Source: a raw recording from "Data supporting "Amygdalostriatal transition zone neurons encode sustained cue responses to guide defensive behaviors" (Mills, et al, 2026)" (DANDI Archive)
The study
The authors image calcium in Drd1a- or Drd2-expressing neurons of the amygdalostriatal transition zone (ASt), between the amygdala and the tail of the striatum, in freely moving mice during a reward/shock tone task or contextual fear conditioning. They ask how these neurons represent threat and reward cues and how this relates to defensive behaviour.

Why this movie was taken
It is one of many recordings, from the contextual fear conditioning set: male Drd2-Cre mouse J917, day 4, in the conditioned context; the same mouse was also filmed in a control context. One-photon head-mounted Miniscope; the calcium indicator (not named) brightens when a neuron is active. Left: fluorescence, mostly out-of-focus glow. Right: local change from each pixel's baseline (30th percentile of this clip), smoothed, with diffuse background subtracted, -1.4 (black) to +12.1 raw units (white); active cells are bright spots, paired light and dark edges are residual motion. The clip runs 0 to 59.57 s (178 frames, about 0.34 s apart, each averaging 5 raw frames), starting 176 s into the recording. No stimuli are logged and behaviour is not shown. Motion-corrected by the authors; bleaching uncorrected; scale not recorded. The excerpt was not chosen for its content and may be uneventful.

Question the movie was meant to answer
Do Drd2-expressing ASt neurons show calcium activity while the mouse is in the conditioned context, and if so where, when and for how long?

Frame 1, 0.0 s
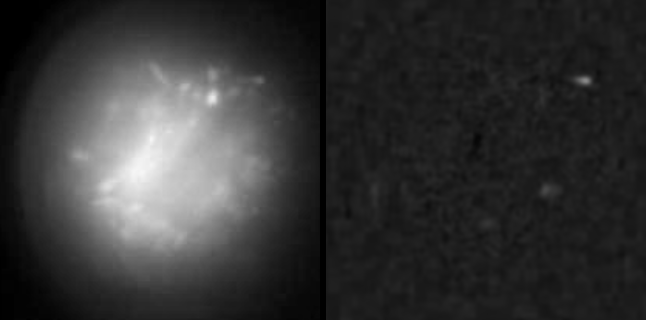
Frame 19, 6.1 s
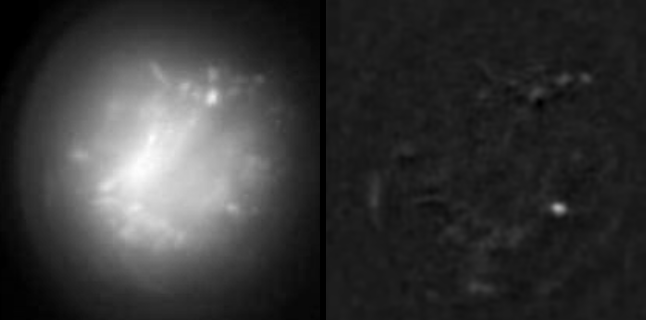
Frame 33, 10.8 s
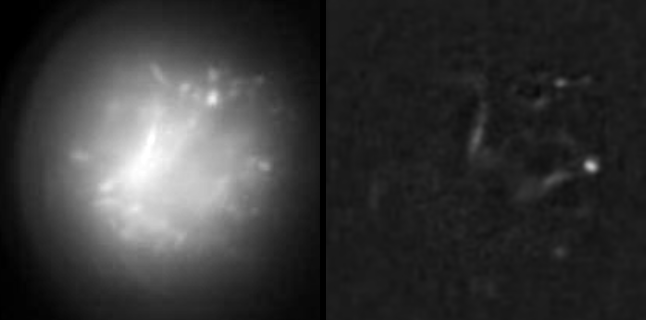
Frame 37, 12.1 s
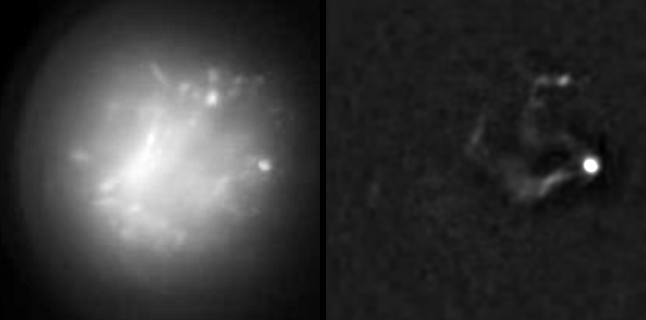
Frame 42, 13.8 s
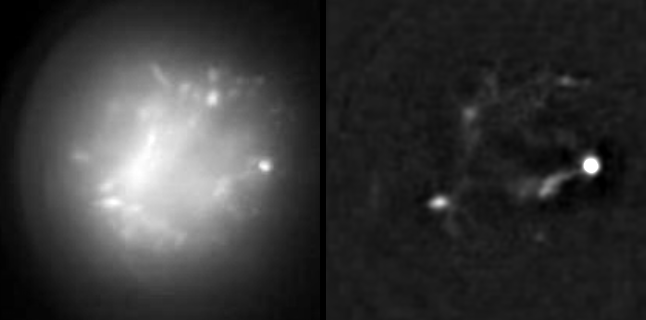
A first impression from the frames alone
Calcium decay differs several-fold between Drd2 neurons and repeats within a cell; the slow cells lie toward the edge of the labelled field. Seen: the soma of 23 and 37 s is almost dark about 2 s after its peak, while the first soma is still visible about 15 s after onset. The notes measured about 1 s, 2 s and 6 s for three classes, stable across repeats. In the frames the slow cells sit toward the periphery and the fast pair among other labelled cells. Established: buffering, indicator concentration, extrusion and residual spiking all set decay, and Drd2-Cre lines can also label striatal cholinergic interneurons. Inference: the split may mark a minority cell type or high expressors, and event duration would then be a poor proxy for spiking duration.

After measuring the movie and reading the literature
Calcium fading speed differs between neurons, some retested
In one mouse, the calcium glow of 11 labelled sources faded over about 1 to 5 seconds; five well-matched sources, only one of them from the slowest group, kept nearly the same fading time in a second recording, the slow ones were not reliably nearer the edge, and such cell-to-cell differences are already known.

Two tests limit this finding. Of three cells named as slow, only one could be measured again; the other two gave one decay each and were silent in the second recording. And the claim that slow cells lie toward the edge failed (rho 0.24, p 0.43 in 13 sources; conflicting signs between mice).

What is seen: when these neurons stop brightening, the glow fades at speeds that differ about five-fold. Across 11 sources and 21 fitted events, time constants run from about 0.8 s to 4.8 s. The unclipped raw panel agrees. Simulated frame averaging leaves the constants unchanged and baseline choice moves them little. Clipping does exaggerate the first soma's plateau: it peaks at 14.5 s and falls at once.

Does a cell keep its speed? Within the clip, yes for fast and intermediate cells (ICC 0.93, five sources). In the control-context movie of the same mouse, six ROIs match within 3 px (rho 0.89, p 0.019); five agree within 25% and one does not (3.77 vs 6.05 s). Looser matching gives eight, with a second disagreement (2.98 vs 9.58 s). Without the first soma and the disagreeing ROI only four remain, too few to decide. In other mice, J907 and J904 agree (ICC 0.71, 0.65), whereas J908 and J895 do not (0.10, 0.07); after filtering they could not be tested. I therefore claim stability for this mouse only.

Event size is not the main cause: size and rise explain 13% of the variance, and two cells with equal peaks differ five-fold. Decay forms a continuum without support for two classes.

The cause is untested. I infer graded calcium handling or indicator state. Continued, waning firing remains a serious rival: longer-rising events decay more slowly (rho 0.62, p 0.02) and two slow tails steepen late. High expression lacks support, since resting brightness does not predict decay (rho 0.18). Nothing identifies cell type; cholinergic somata decay at about 4.35 s with another indicator (PMC6338468).

The source-paper passages I read do not analyse decay. The nearest paper opened, PMC7518847, already reports substantial neuron-to-neuron variability in decay within a type, with spikes recorded. What is left is a new place and indicator, and persistence across two recordings in five matched ROIs. The practical inference is modest: raw event length here need not equal firing length, though the paper's electrophysiology shows sustained responses independently of the indicator.

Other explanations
1. Continued or slowly waning firing typical of each cell (about 0.24). For: rho 0.62 between tau and rise plus plateau (inflated by clipping), late steepening, long large events in the first soma each time. Against: smooth tails, slow decay after a 1 s rise in the neuron of 18 s. Not excluded. 
2. Burst-size slowing of the indicator (about 0.05). For: jGCaMP7f slows 77 to 126 ms from 1 to 10 pulses in boutons (PMC12045362); second soma 1.26 to 1.55 s with the larger event. Against: too small; tau vs amplitude rho 0.19 p 0.54; matched pairs. 
3. Minority cell type, e.g. cholinergic (about 0.07). For: cholinergic somata decay at median 4.35 s in vivo (PMC6338468), with the different indicator GCaMP6s. Against: no support for two groups; a D2-Cre line gave mainly the expected projection (PMC4382118), which does not exclude a minority. No staining. 
4. Processing (about 0.04). Simulated 5-frame averaging plus 3-frame smoothing left taus of 0.2-5 s unchanged. Baseline percentile 5 to 40 moves the slow cells only within 4.2-5.4 s and the fast soma within 0.82-0.93. Raw panel agrees. Neighbour mixing in one-photon images probably lowers repeatability in crowded fields, and may contribute to intermediate values. 
5. Lens-edge optics: not supported.

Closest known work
Nearest: PMC7518847 (opened, passages): simultaneous spikes and GCaMP6 in cortical pyramidal neurons; 'substantial variability' of fitted parameters across neurons, ascribed to expression, influx and extrusion. Same: cell-to-cell decay differences within a type. Left as new: the same in Drd2-Cre ASt cells with GCaMP7f, and persistence between two recordings in 5 strictly matched ROIs of one mouse. 
PMC12045362 (opened, passages): jGCaMP7f slows with spike number; too small. 
PMC12044035 (opened, passages): spinal neurons 3.1-4.4 s vs cortex 0.8 s; differences between cell types; mainly ex vivo, GCaMP6s. 
PMC6338468 (opened, passages): striatal cholinergic somata 4.35 s, GCaMP6s, no comparison with Drd2 projection cells. 
PMC8177503 (opened, passages): decay measured per recording in dopamine neurons. 
PMC10060165 (opened, passages): nuclear calcium is slower. 
PMC9699699 (opened, passages): jGCaMP7b enters nuclei in a subpopulation of cultured neurons. 
PMC4382118 (opened, passages): D2-Cre validation. PMC4760968 (opened, passages): inference with decay as a free parameter.

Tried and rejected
Edge location as a rule. Discrete classes (low power). Amplitude. Resting brightness. Clipping, averaging and baseline choice. 
Cross-session matching depended on selection: 11 loosely matched ROIs gave rho 0.93; 8 pairs chosen after seeing the values gave 0.98, which I no longer rely on; a fixed rule gave 0.89 (N=6, 3 px) and 0.81 (N=8, 6 px). 
(219,189): I took it for a process of the first soma (correlation 0.78 here) but it is only 0.19 in control, so excluding it is not well justified. (196,192) follows the first soma in both (0.60, 0.66). (148,140) is an elongated streak. The 24.9 s source failed the footprint filter of a check. 
Low ICC in J908 and J895 (0.10, 0.07) counts against a general claim; crowding is my inferred reason.

